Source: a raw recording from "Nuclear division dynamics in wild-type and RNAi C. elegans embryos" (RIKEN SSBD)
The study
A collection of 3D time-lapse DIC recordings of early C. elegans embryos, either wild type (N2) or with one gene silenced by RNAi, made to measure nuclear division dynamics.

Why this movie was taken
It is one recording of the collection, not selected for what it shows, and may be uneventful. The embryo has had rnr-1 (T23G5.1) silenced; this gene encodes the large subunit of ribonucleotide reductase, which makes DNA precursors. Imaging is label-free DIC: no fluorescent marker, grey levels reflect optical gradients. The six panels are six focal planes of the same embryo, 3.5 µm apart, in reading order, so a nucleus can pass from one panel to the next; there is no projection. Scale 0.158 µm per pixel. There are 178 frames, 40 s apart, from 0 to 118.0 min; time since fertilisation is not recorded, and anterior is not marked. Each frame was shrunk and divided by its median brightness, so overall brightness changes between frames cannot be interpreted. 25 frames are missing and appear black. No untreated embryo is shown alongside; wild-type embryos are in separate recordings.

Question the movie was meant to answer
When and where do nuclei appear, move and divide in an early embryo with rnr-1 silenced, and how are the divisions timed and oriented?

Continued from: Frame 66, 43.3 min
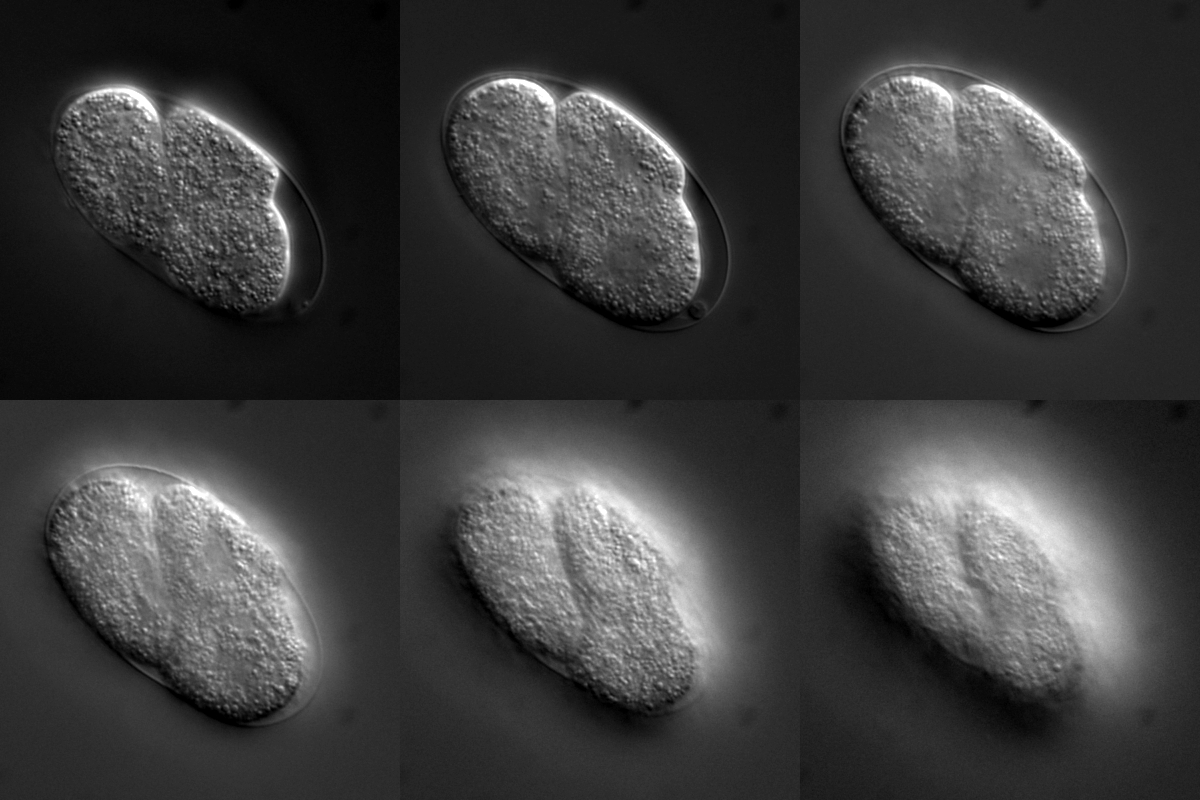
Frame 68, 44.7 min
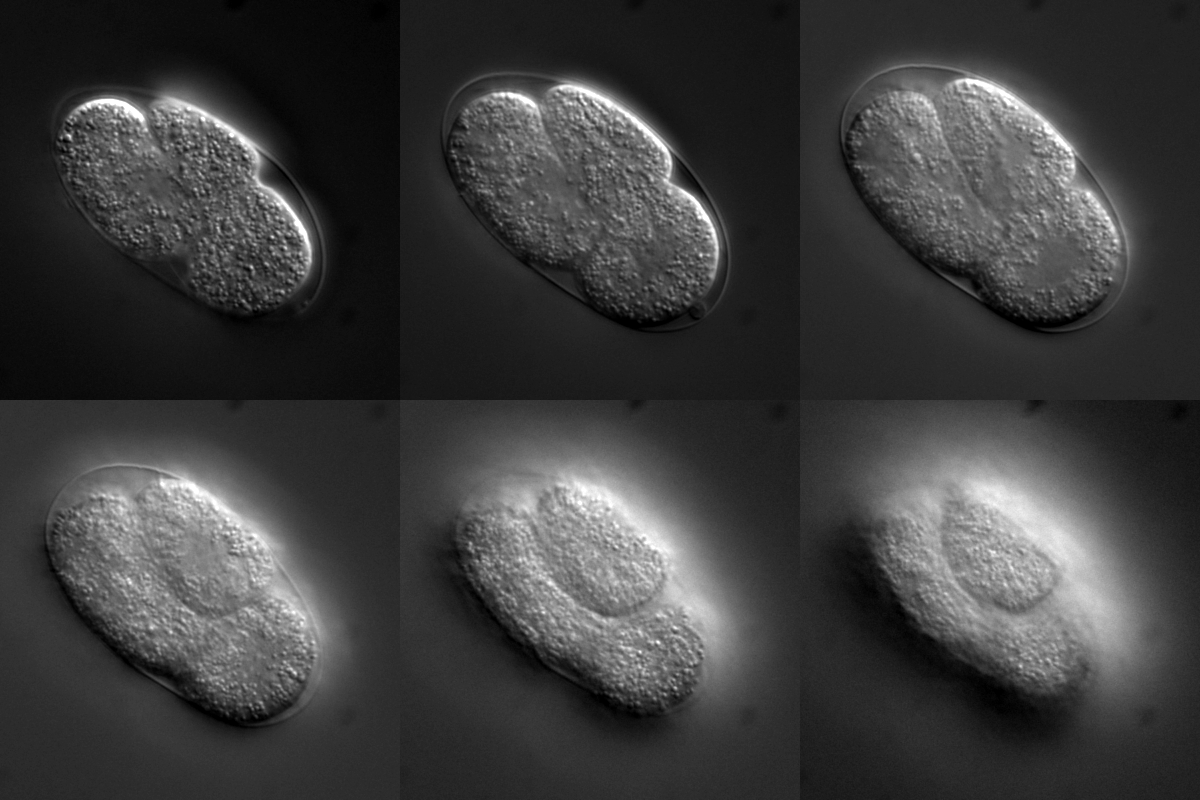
The presumed AB half is cleaving and skewing into the oblique layout that, in wild type, sets the dorsoventral axis. By 44.0 min its anterior notch had shifted toward one flank. One prospective daughter, likely ABa, then swelled into the empty anterior shell space, while the other, likely ABp, slid back beside P1. The elongating spindle is probably turning because the eggshell confines it. Granule-poor areas in both daughters fit separated asters.

A curved boundary appeared around the ABp-like cell in the deepest planes by 44.0 min and sharpened by 44.7. In upper planes the AB furrow is still only a partial notch, so sealing is unproven.

Around that cell, P1 and ABa-like cytoplasm form a granular crescent without a clear dividing line in the deep planes, although a cleft has opened between them on the opposite flank. The first cleavage may be incomplete there, or the membrane may lie obliquely. P1 shows no furrow of its own, consistent with AB-first timing.

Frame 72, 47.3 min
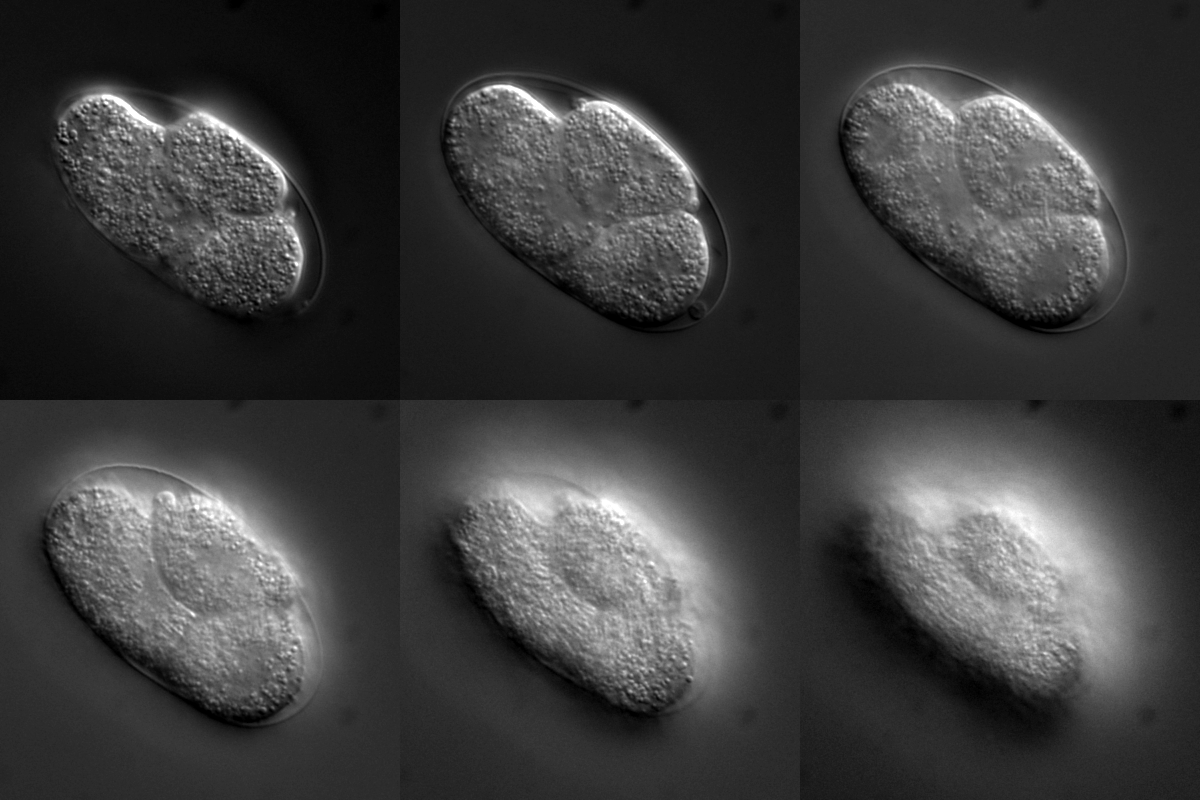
The second round of furrowing is closing unevenly, leaving an ABp-like cell outlined while the ABa-like and P1 regions look increasingly continuous. Between ABp and ABa, the cleft narrows to a slit by 46.0 min, then their faces press together along a sharp boundary. This resembles the flattening of sister cells after division, probably through adhesion and falling cortical tension, and it suggests that AB's cleavage has gone far on this side.

On the opposite flank, the cleft between ABa and P1 shallows from 45.3 min and is nearly smooth by 47.3, with granular cytoplasm running past it and no membrane visible. An incomplete first cleavage or an oblique, low-contrast membrane would both explain this.

The cleft between ABp and P1 opens into a wider notch in the uppermost plane by 47.3 min, and ABp's deep outline shrinks and fades. ABp may be rounding away from the deep surface as its neighbours change shape. P1 keeps a granule-poor patch near its posterior end, either an aster or a nucleus, and has no distinct furrow of its own. DIC cannot tell whether DNA bridges are obstructing closure.

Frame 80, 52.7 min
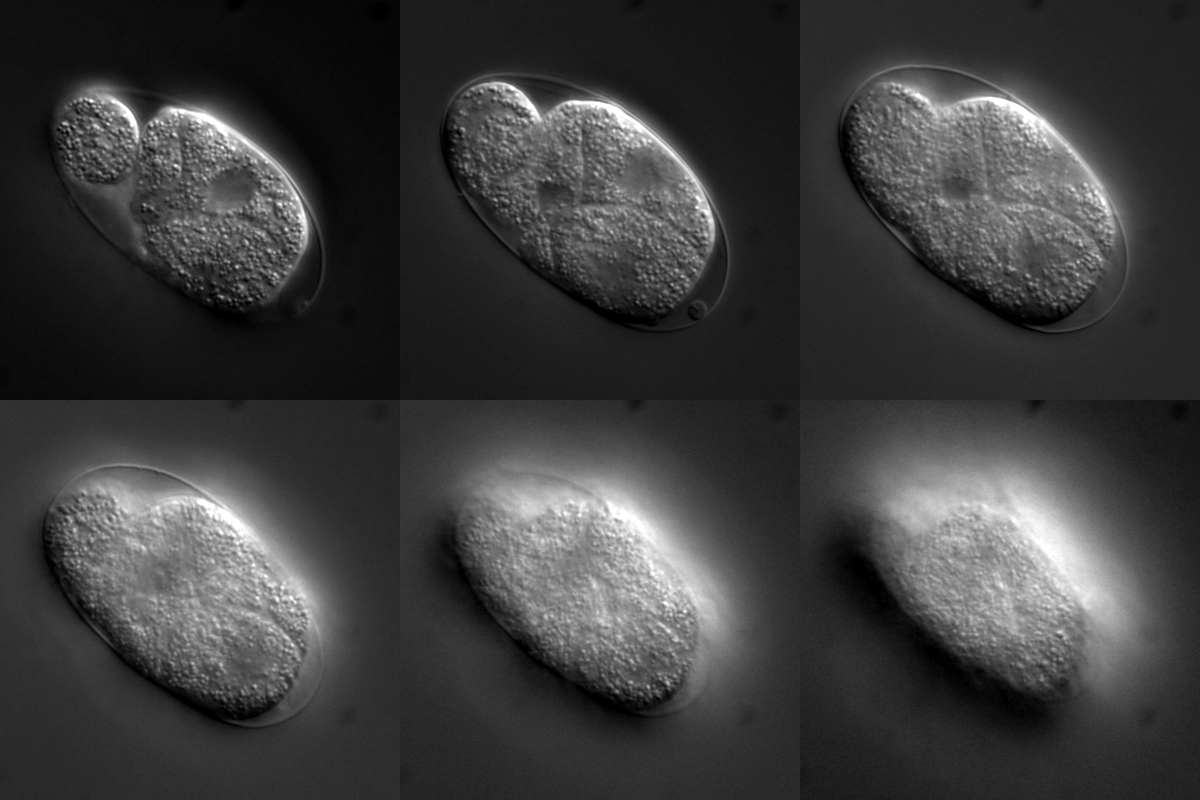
P1 has now begun its own division, pinching a small, P2-like cell from its posterior end and leaving an EMS-like daughter against the AB pair. At 48.0 min P1 shows only a small secondary notch; by 50.0 the posterior bud is nearly spherical and separate in the uppermost plane. The unequal, lengthwise cleavage implies that P1 kept its polarity. Its furrow trails AB's by about 5 min, against 2–3 min in wild-type recordings of the collection, which fits the stronger checkpoint slowing of P1 seen with scarce dNTPs (PMC5058509).

ABp has rebuilt a nucleus by 50.0 min, seen as a smooth, granule-free body, and EMS by 51.3. These are the first recognisable nuclei since the zygote's broke down, and they lie close to each other, either side of the first-cleavage boundary. Their sisters ABa and P2, farther from that plane, show none. Probably each second division failed to pull its chromosomes apart and left them near the first cleavage plane, but DIC cannot say which DNA either nucleus holds.

By 52.0–52.7 min boundaries separate ABa, ABp and EMS as the cells flatten together, so a membrane does divide ABa from the P1 lineage in the upper planes. P2's boundary is less distinct in deeper planes, so its sealing is unproven.

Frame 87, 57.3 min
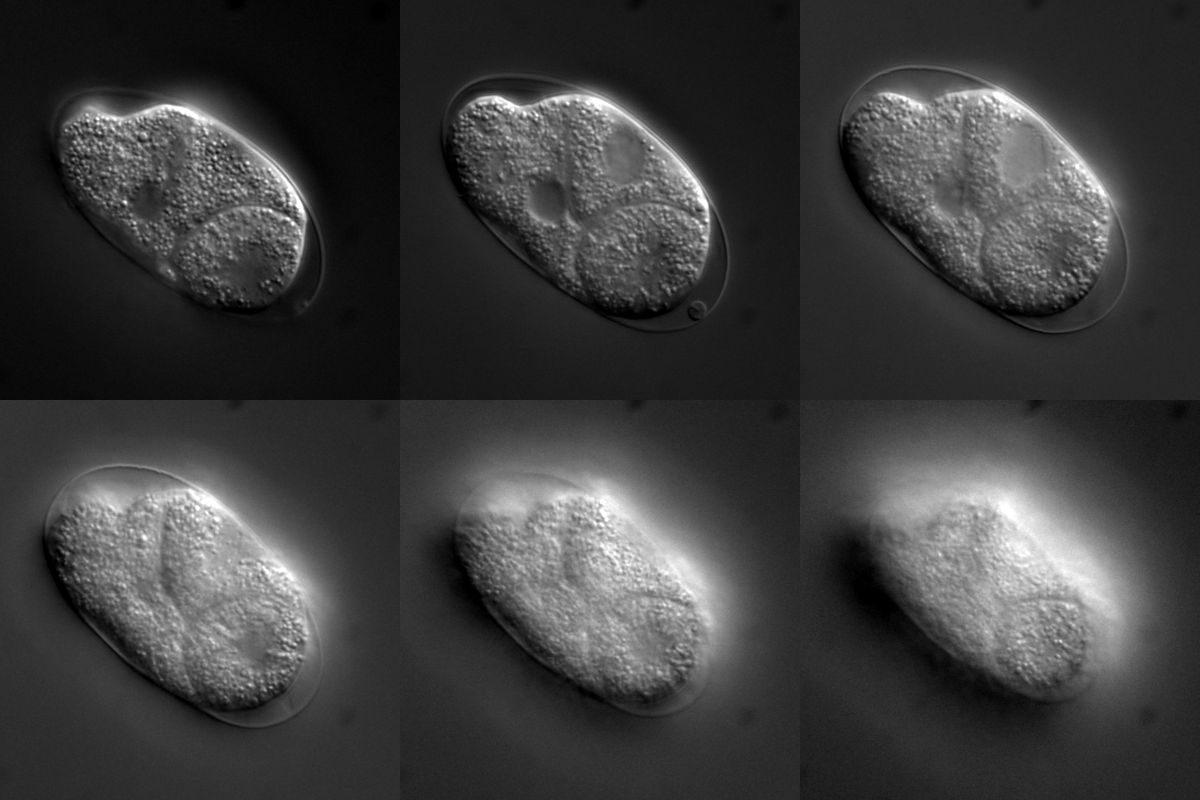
The four cells are settling inside the shell, but P2's separation from EMS is now in doubt. P2's sphere flattened against its neighbour by 54.0 min. Their boundary was blurred at 54.7 and missing by 56.7, leaving only a shallow notch and apparently continuous granular cytoplasm. Furrow regression is likely, perhaps through trapped DNA, but an oblique boundary could also vanish in DIC. I see no distinct P2 nucleus.

The cells have probably rolled partly around the long axis. The ABp nucleus sank out of the uppermost plane as the EMS nucleus rose into it, while the polar body stayed in the same plane. A cleft between EMS and ABa opened around 53.3–54.7 min, then EMS filled it.

ABa has gained a curved outline that now reaches the deepest plane, suggesting cortical tension. Its diffuse granule-poor centre is not clearly a nucleus. ABp and EMS nuclei have enlarged and sharpened, showing that both remain in interphase or early prophase, with no spindle visible.

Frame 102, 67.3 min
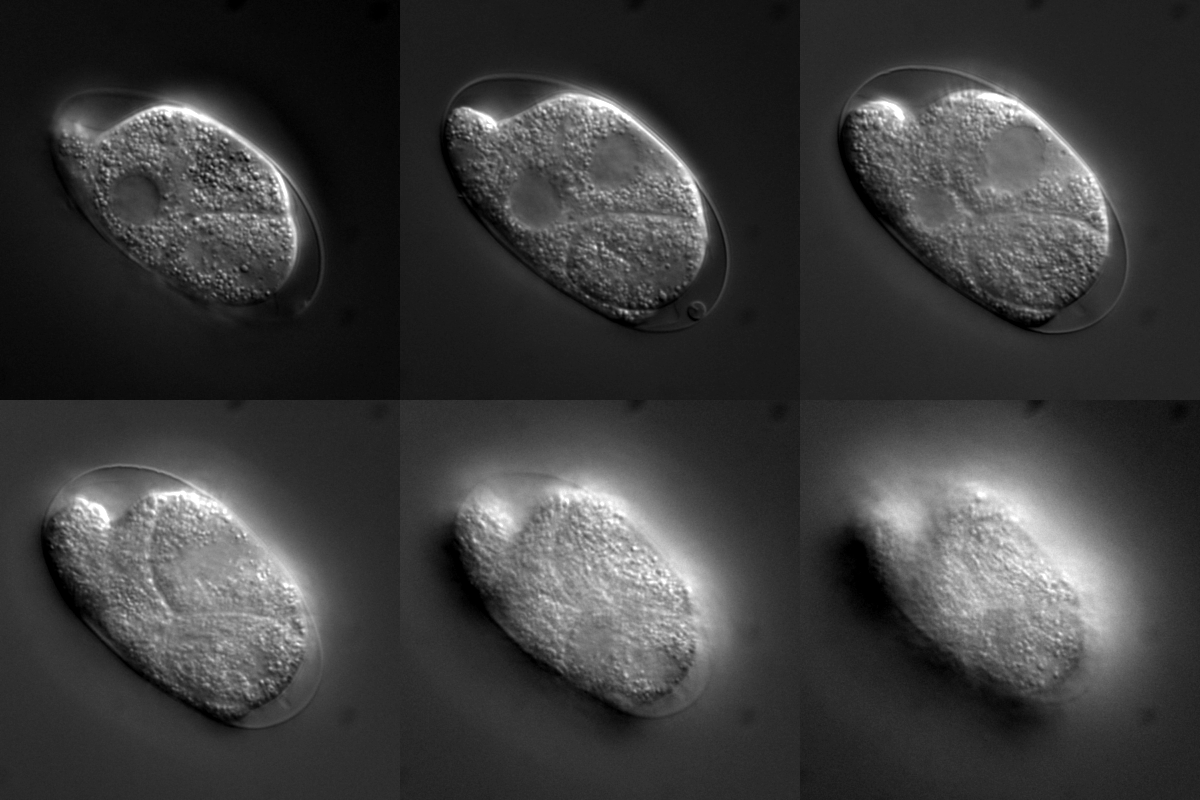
ABa has attempted a cleavage and failed, while ABp and EMS kept their nuclei intact. ABa was still rounded at 58.7 min, its anterior cortex became ragged by 60.7, and a deep notch split that end into two lobes at 62.7. By 65.3 the notch had gone, and ABa now lies flattened against its neighbours along a nearly straight boundary, with only diffuse granule-poor patches.

In wild type, ABa and ABp divide almost together, so this asynchrony is abnormal. ABa never showed a clear nucleus. It may have received little or no DNA, leaving its centrosome and cortical cycles to run without a replication checkpoint, while nucleated ABp and EMS are held back. DIC cannot prove this.

The EMS nucleus has enlarged and stays sharp. The ABp nucleus has also grown, but its edge is softer at 67.3, perhaps nearing envelope breakdown.

P2's shallow notch has deepened again, making a rounded posterior lobe still without a visible nucleus or complete partition. Renewed cortical contraction is likely.

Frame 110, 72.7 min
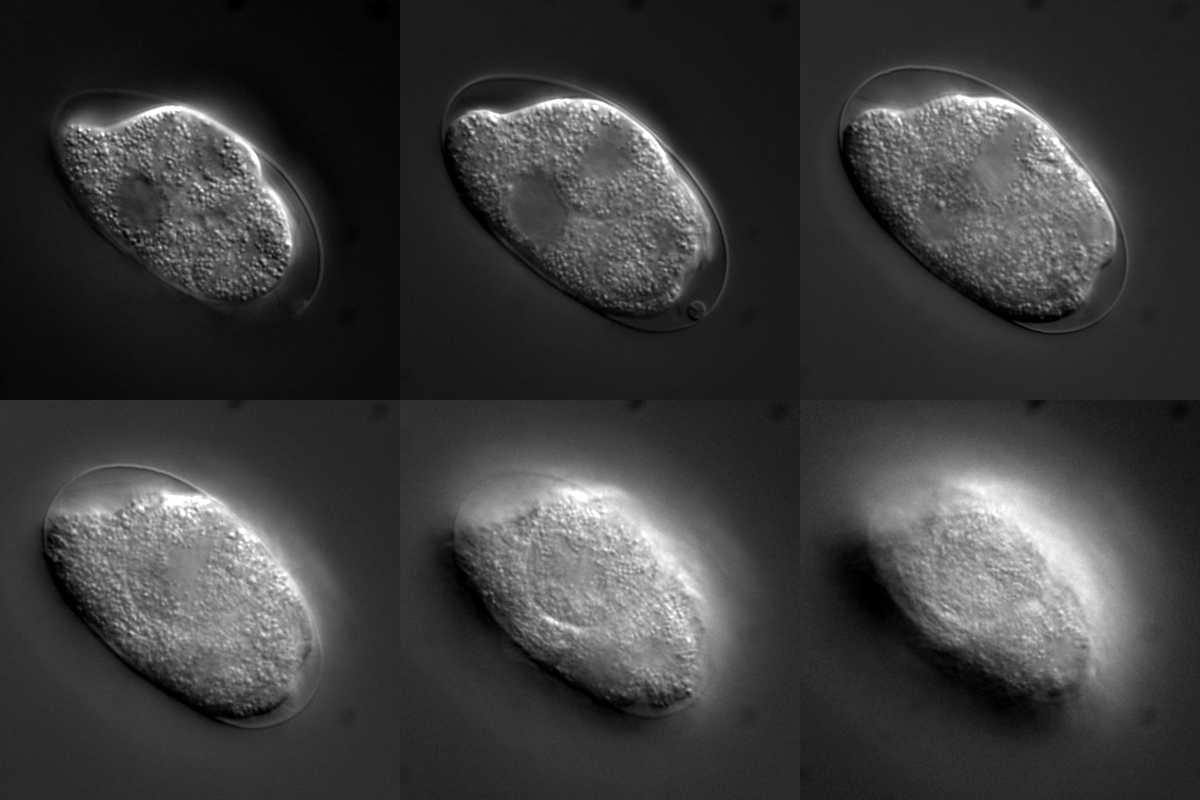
ABp has entered mitosis while EMS keeps an intact nucleus. The ABp nuclear outline is crisp at 68.0 min, smaller at 68.7 and gone by 69.3, bracketing envelope breakdown, and the cell's deep boundary becomes a rounded arc, as expected from mitotic cortical stiffening. A granule-poor patch appears in its uppermost plane and another remains deeper, probably spindle poles and asters, suggesting a spindle tilted through the focal planes. Its nucleus had lasted about 18–19 min, against roughly 11 min in a wild-type recording, which fits checkpoint delay.

The straight ABp–ABa boundary fades from the uppermost plane at 70.7 min and from the upper three by 72.7, while a deep arc around ABp persists. ABp's rounding would pull the shared membrane out of these planes, so fading alone does not show that AB's cleavage regressed. By 72.7 min a notch deepens on the adjoining flank and ABa's anterior cortex turns ragged, consistent with renewed contraction.

P2's lobe flattens into EMS at 70.7 min, but a shallow notch is back at 72.0–72.7, so the posterior cortex contracts and relaxes repeatedly without a lasting P2. The EMS nucleus remains large, its edge slightly softer.

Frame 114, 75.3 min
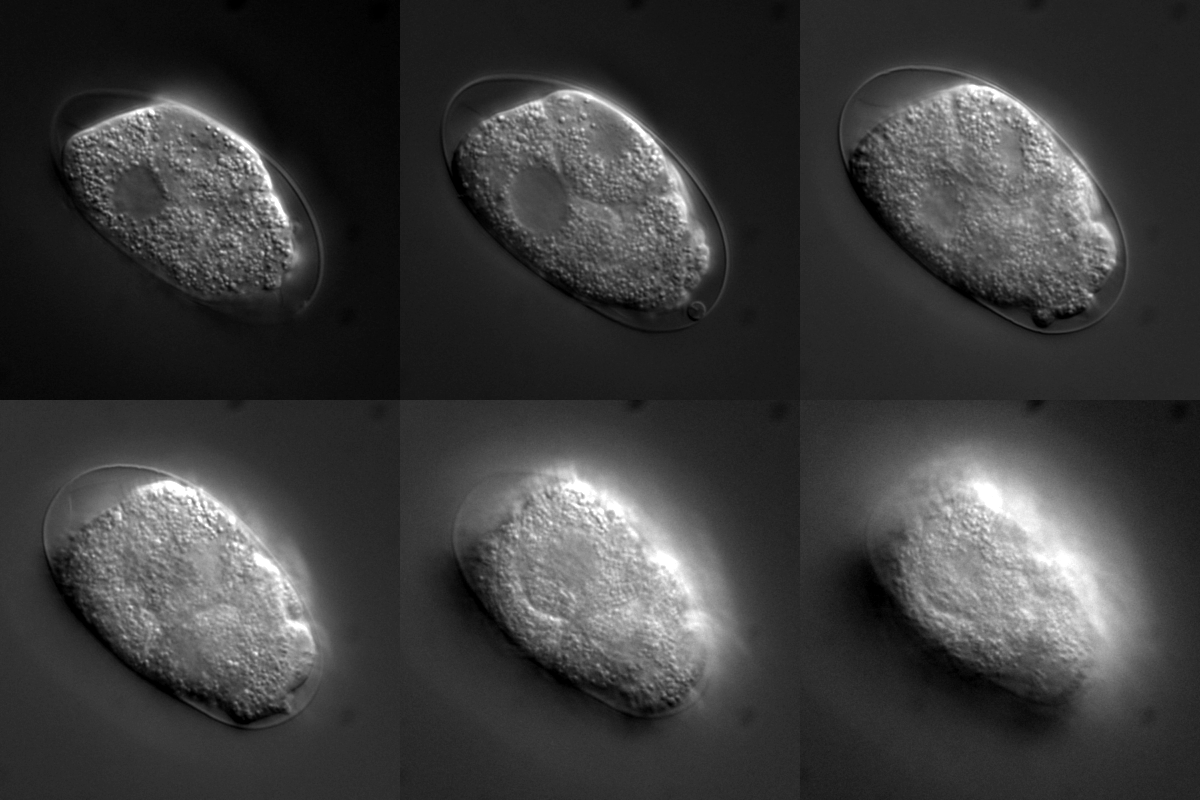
ABa appears to be in another strong round of cortical contraction. Its ragged anterior surface breaks into several lobes and clefts by 75.3 min, now reaching the middle planes, with a small rounded protrusion that is probably a bleb rather than a daughter cell. This comes about 12–13 min after its failed cleavage, again without a clear nucleus, supporting my guess that its cytoplasmic cycle continues without replication control. Embryos stripped of all chromosomes likewise keep duplicating their centrosomes periodically, although they fail cytokinesis (PMC10627822). A granule-poor patch near its boundary with ABp could be an aster, or a re-forming nucleus.

ABp has not visibly divided some 6–7 min after envelope breakdown. The notch on its flank sharpens at 73.3 min but is shallow by 75.3, so it more likely reflects tension at the ABp–ABa border than productive cytokinesis. Its granule-poor patches persist, fitting a lingering spindle or mitotic exit.

The notch between P2's lobe and EMS flattens by 74.0 min. By 75.3 min a faint line runs inward from the neighbouring flank, marking the EMS–ABp boundary, so these two cells are still separated there. The EMS nucleus stays intact and looks crisper in the uppermost plane, probably having shifted upward, so the softer edge noted earlier did not herald mitosis.

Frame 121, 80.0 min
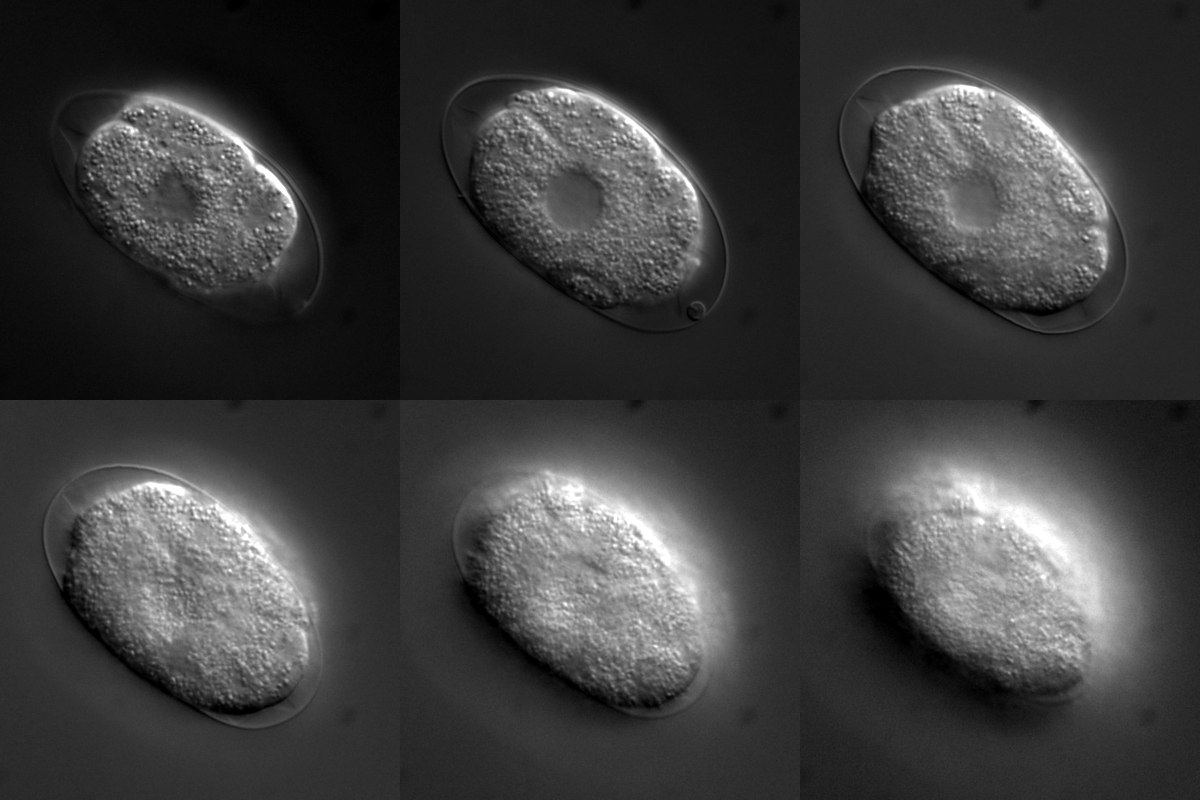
The EMS nucleus is migrating toward the middle of the embryo, along the boundary with ABp. It stays intact as it moves about 5 µm forward between 75.3 and 79.3 min, reaching the third plane clearly by 78.0–78.7. A V-shaped boundary bends round the ABp side of the nucleus in the middle plane at 78.0–79.3 min, and a line runs from there to the posterior flank until about 80, so EMS and ABp have not merged along this border. No membrane can be followed between EMS and ABa, where an opening or only an oblique boundary is possible. Microtubules probably re-centre the nucleus as EMS changes shape, since the ABp line does not move forward with it.

ABa's lobes collapse into a nearly smooth anterior surface by 80.0 min, so this contraction also failed to give a visible division. ABp loses its rounded deep outline by about 77–78 min, as expected at mitotic exit, but no paired daughter nuclei are clear, so its mitosis has probably not separated chromosomes into two nuclei.

The posterior cortex withdraws from the shell and forms a new notch from 78.7 min, either renewed contraction of P2's side or the point where the EMS–ABp boundary meets the surface. EMS, still nucleated, remains in prolonged interphase or prophase, consistent with checkpoint restraint.

